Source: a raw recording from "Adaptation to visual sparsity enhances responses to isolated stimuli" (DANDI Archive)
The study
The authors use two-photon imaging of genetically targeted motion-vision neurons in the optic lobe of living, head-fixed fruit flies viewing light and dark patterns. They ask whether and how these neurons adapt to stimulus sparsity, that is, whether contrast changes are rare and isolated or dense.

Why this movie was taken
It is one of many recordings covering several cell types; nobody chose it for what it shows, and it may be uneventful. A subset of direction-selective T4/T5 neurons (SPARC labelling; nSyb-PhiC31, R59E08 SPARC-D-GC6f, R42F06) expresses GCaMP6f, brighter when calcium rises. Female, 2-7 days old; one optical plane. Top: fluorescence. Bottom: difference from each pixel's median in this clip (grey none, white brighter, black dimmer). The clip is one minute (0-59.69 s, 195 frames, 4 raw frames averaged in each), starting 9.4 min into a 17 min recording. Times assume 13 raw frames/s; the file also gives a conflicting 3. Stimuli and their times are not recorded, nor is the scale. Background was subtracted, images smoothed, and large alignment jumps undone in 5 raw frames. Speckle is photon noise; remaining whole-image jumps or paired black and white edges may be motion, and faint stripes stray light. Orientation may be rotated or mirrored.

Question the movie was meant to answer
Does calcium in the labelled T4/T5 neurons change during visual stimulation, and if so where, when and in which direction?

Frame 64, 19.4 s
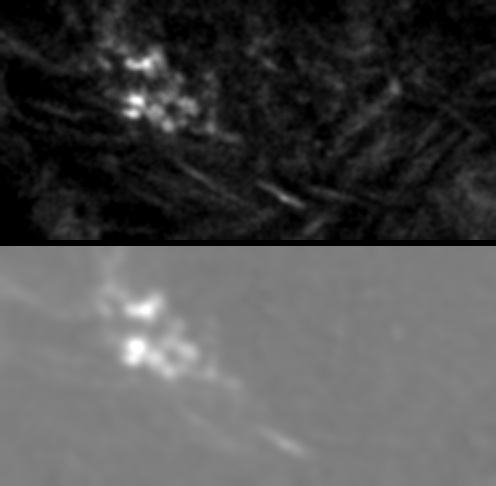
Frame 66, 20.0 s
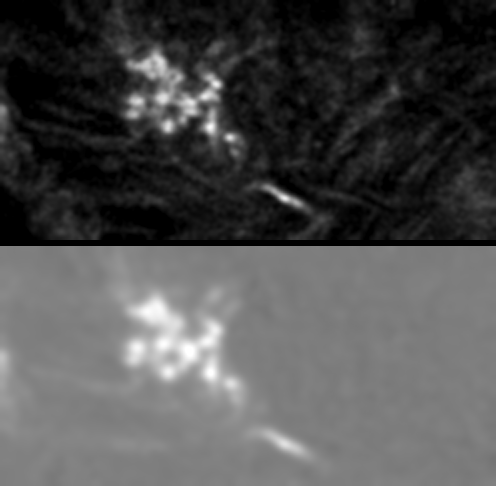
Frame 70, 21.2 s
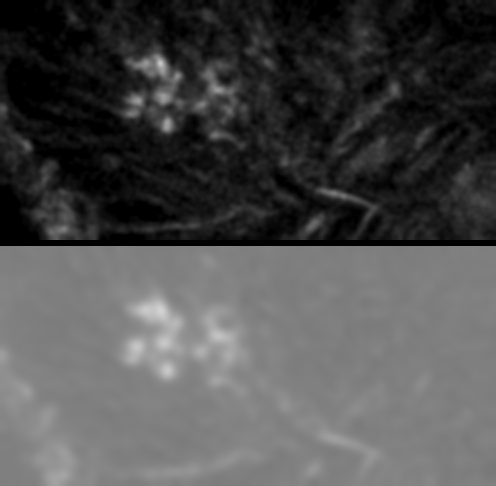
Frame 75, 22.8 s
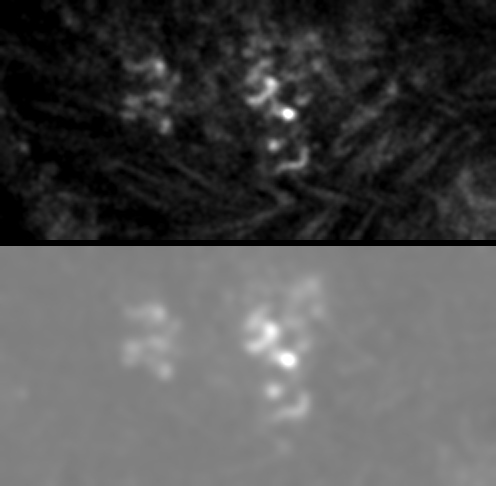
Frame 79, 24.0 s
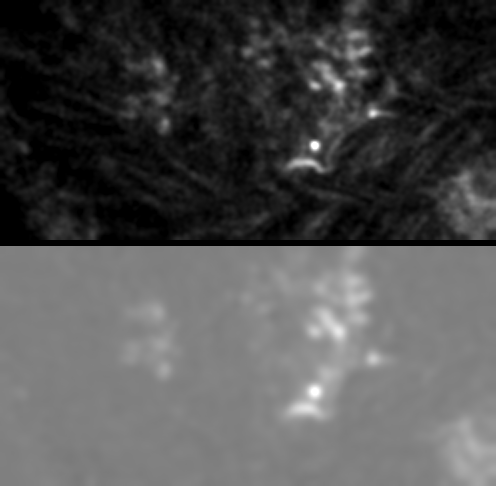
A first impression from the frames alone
Two interleaved sequences: tract neurites and the diffuse patch seem to repeat after about 30.5-31 s, the beads and branches after about 28.6 s. Seen: beads, arch with round bead, and far branches recur about 28.6 s apart, as do the margin and its curved neurites (e.g. arch/bead 24.0 and 52.6 s). Other structures at apparently the same positions recur later: parallel oblique strands 16.9 and about 47.7 s, short oblique neurite 19.4-20.3 and about 50.5 s, the next neurite along 21.2 and 52.3 s, diffuse patch 23.7-24.0 and 54.2-54.8 s. Within each wave these keep nearly the same spacing, so they look like a second ordered front whose phase against the beads changed by roughly 2 s. This would explain why the 'opening' strands seemed missing from wave 2 and why the patch came late. It also weakens the idea in the notes that the neurite at 52.3 s serves the hook, since a neurite there lit at 21.2 s without it. Inference: two populations (perhaps T4 and T5, or two subtypes) follow different features, such as the two edges of a bar whose polarity swapped between sweeps, which would move one lag up and the other down. A change of stimulus speed alone would not shift just one set.

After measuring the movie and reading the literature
Two cell groups swap order between visual sweeps
As two similar waves of activity cross a fly's motion-detecting neurons, one set of fibres repeats after about 28.6 seconds and a smaller, partly intermingled set after about 30.5 seconds, as ON and OFF motion cells would if they followed the two edges of bars of opposite contrast, but only one pair of waves was seen and the stimulus record that would prove this is missing.

What could not be tested comes first. The stimulus is unrecorded, so contrast and cell identity are inferred, and neither of two other T4/T5 movies contains a same-direction repeat (0 of 2). Everything rests on one pair of sweeps in one fly.

A calcium wave crosses the field from left to right at about 16-28 s and again at about 46-56 s. The first reader proposed that two sets of structures repeat at different intervals. Measurement bears this out: pixel lags peak at 93 and 99 frames, 28.6 and 30.5 s, and ROIs picked by brightness split the same way by three timing measures. After merging ROIs that share a trace, 23 of 35 units are short-lag, 8 long-lag, 2 intermediate and 2 outside both. Lag error is about 0.1 frame. Frame averaging and background subtraction cannot produce a 5-6 frame difference between neighbours, though smoothing may blend some.

The split follows anatomy, with exceptions. All 11 ROIs in the left margin and its curved neurites are short-lag; both ROIs in the right patch are long-lag; the bead and branch field is mostly short-lag but 9 of 42 ROIs exceed 96 frames. The first reader gave the beads one lag. In the oblique tract only 7 of 12 ROIs are clean 99-frame repeats; the rest are nearer 104-108 and may be different fibres, and one lower neurite fits neither lag.

Each class crosses at nearly the same speed in both waves, so speed did not change. Among clear bead ROIs, the long-lag ones lead by 3.5 +- 0.65 frames in wave 1 and trail by 2.6 +- 0.54 in wave 2. With intermediate ROIs included the trail shrinks to about 1-1.6, and 7 of 15 close pairs do not reverse. Only four long-lag ROIs carry the clean comparison, and they were chosen by lag.

The simplest explanation is that T4 follows the brightening edge and T5 the darkening edge of a bar whose contrast was opposite in the two sweeps. Separate T4 and T5 dendrite regions with shared axon layers would give two single-lag regions meeting in a mixed one. A differently tilted second stimulus is the main rival; position explains little of the lag, but the rival is not excluded.

The biology is textbook. The nearest opened paper, PMC13211874, already separates T4 and T5 by moving light and dark edges, and the source abstract says sparse stimuli of either polarity engage both pathways. The observation is real, the reader's inference is plausible, and it is best regarded as a display of known ON and OFF motion channels.

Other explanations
1. The second sweep differed in tilt or direction, so lag depends on a second retinal coordinate (0.14). For: tract and patch may view another elevation, and a tail of lags (96-97, 104-108) exists. Against: a quadratic position model explains only 26% of lag among the ROIs with lags of 88-103, and neighbours 9-15 px apart differ by about 5 frames or more.
2. Direction subtypes or other feature-selective classes rather than ON/OFF (0.12). For: four subtypes share the lobula plate; the 33 s event favours long-lag ROIs (13/19 v 14/46, p=0.006), but not significantly by unit (7/10 v 8/23, p=0.13). Against: the same cells answer two same-direction sweeps with swapped order.
3. Speed change alone (<0.02). Against: slopes near 1 and two offsets.
4. Motion, focus, noise, averaging or overlapping fibres (<0.04 for the whole split; likely for some of the odd tract ROIs). Against: sub-pixel shifts, small lag error, same split by three timing measures.

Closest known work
Nearest, PMC13211874 (opened in part): T4 and T5 terminals in a shared field are told apart by contrast-selective responses to moving ON and OFF edges, with ON and OFF bars for tuning. Same: T4/T5 split by light and dark moving features. Differs: known stimuli and response size rather than repeat lag; the passages read do not compare dendrites, tracts and terminals. What is left as new is only the use of repeat lag without a stimulus log.
PMC5582866 (opened in part): T4 responds to onset and T5 to offset of a light pulse; dendrites in medulla and lobula, shared lobula plate layers. Differs: local pulses, no sweeping front.
PMC4496578 (opened in part): separate T4 and T5 fibre paths. Differs: anatomy only.
PMC8371135 (opened in part): contrast-opponent inputs to T5. Differs: input cells.
PMC5047565, PMC6338461, PMC6917495 (not opened; abstracts): direction layers, connectome, T5 voltage.

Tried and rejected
Single common lag: rejected on three timing measures and at unit level. Smooth position or sweep-time dependence: rejected as a full account. Speed change: rejected. Drift and noise: rejected. All beads at 28.6 s: rejected, 9 of 42 above 96 frames. Exactly two lags with no exceptions: rejected, 4 of 35 units outside. Replication in rec_16123729: inconclusive. Long-lag preference for the 33 s event: not significant by unit. Asymmetric swap: not robust. Intermediate ROIs as mixtures: slightly wider in wave 2 (5 v 3-4 frames), suggestive only.
Processing: 4-frame averaging limits timing to 0.31 s and cannot create a 5-6 frame split; background subtraction acts on whole frames and cannot shift one structure against its neighbour; smoothing can blend neighbouring fibres and probably makes some intermediate lags. One optical plane can overlap different fibres. The one-minute excerpt is the real limit: it holds only two sweeps.

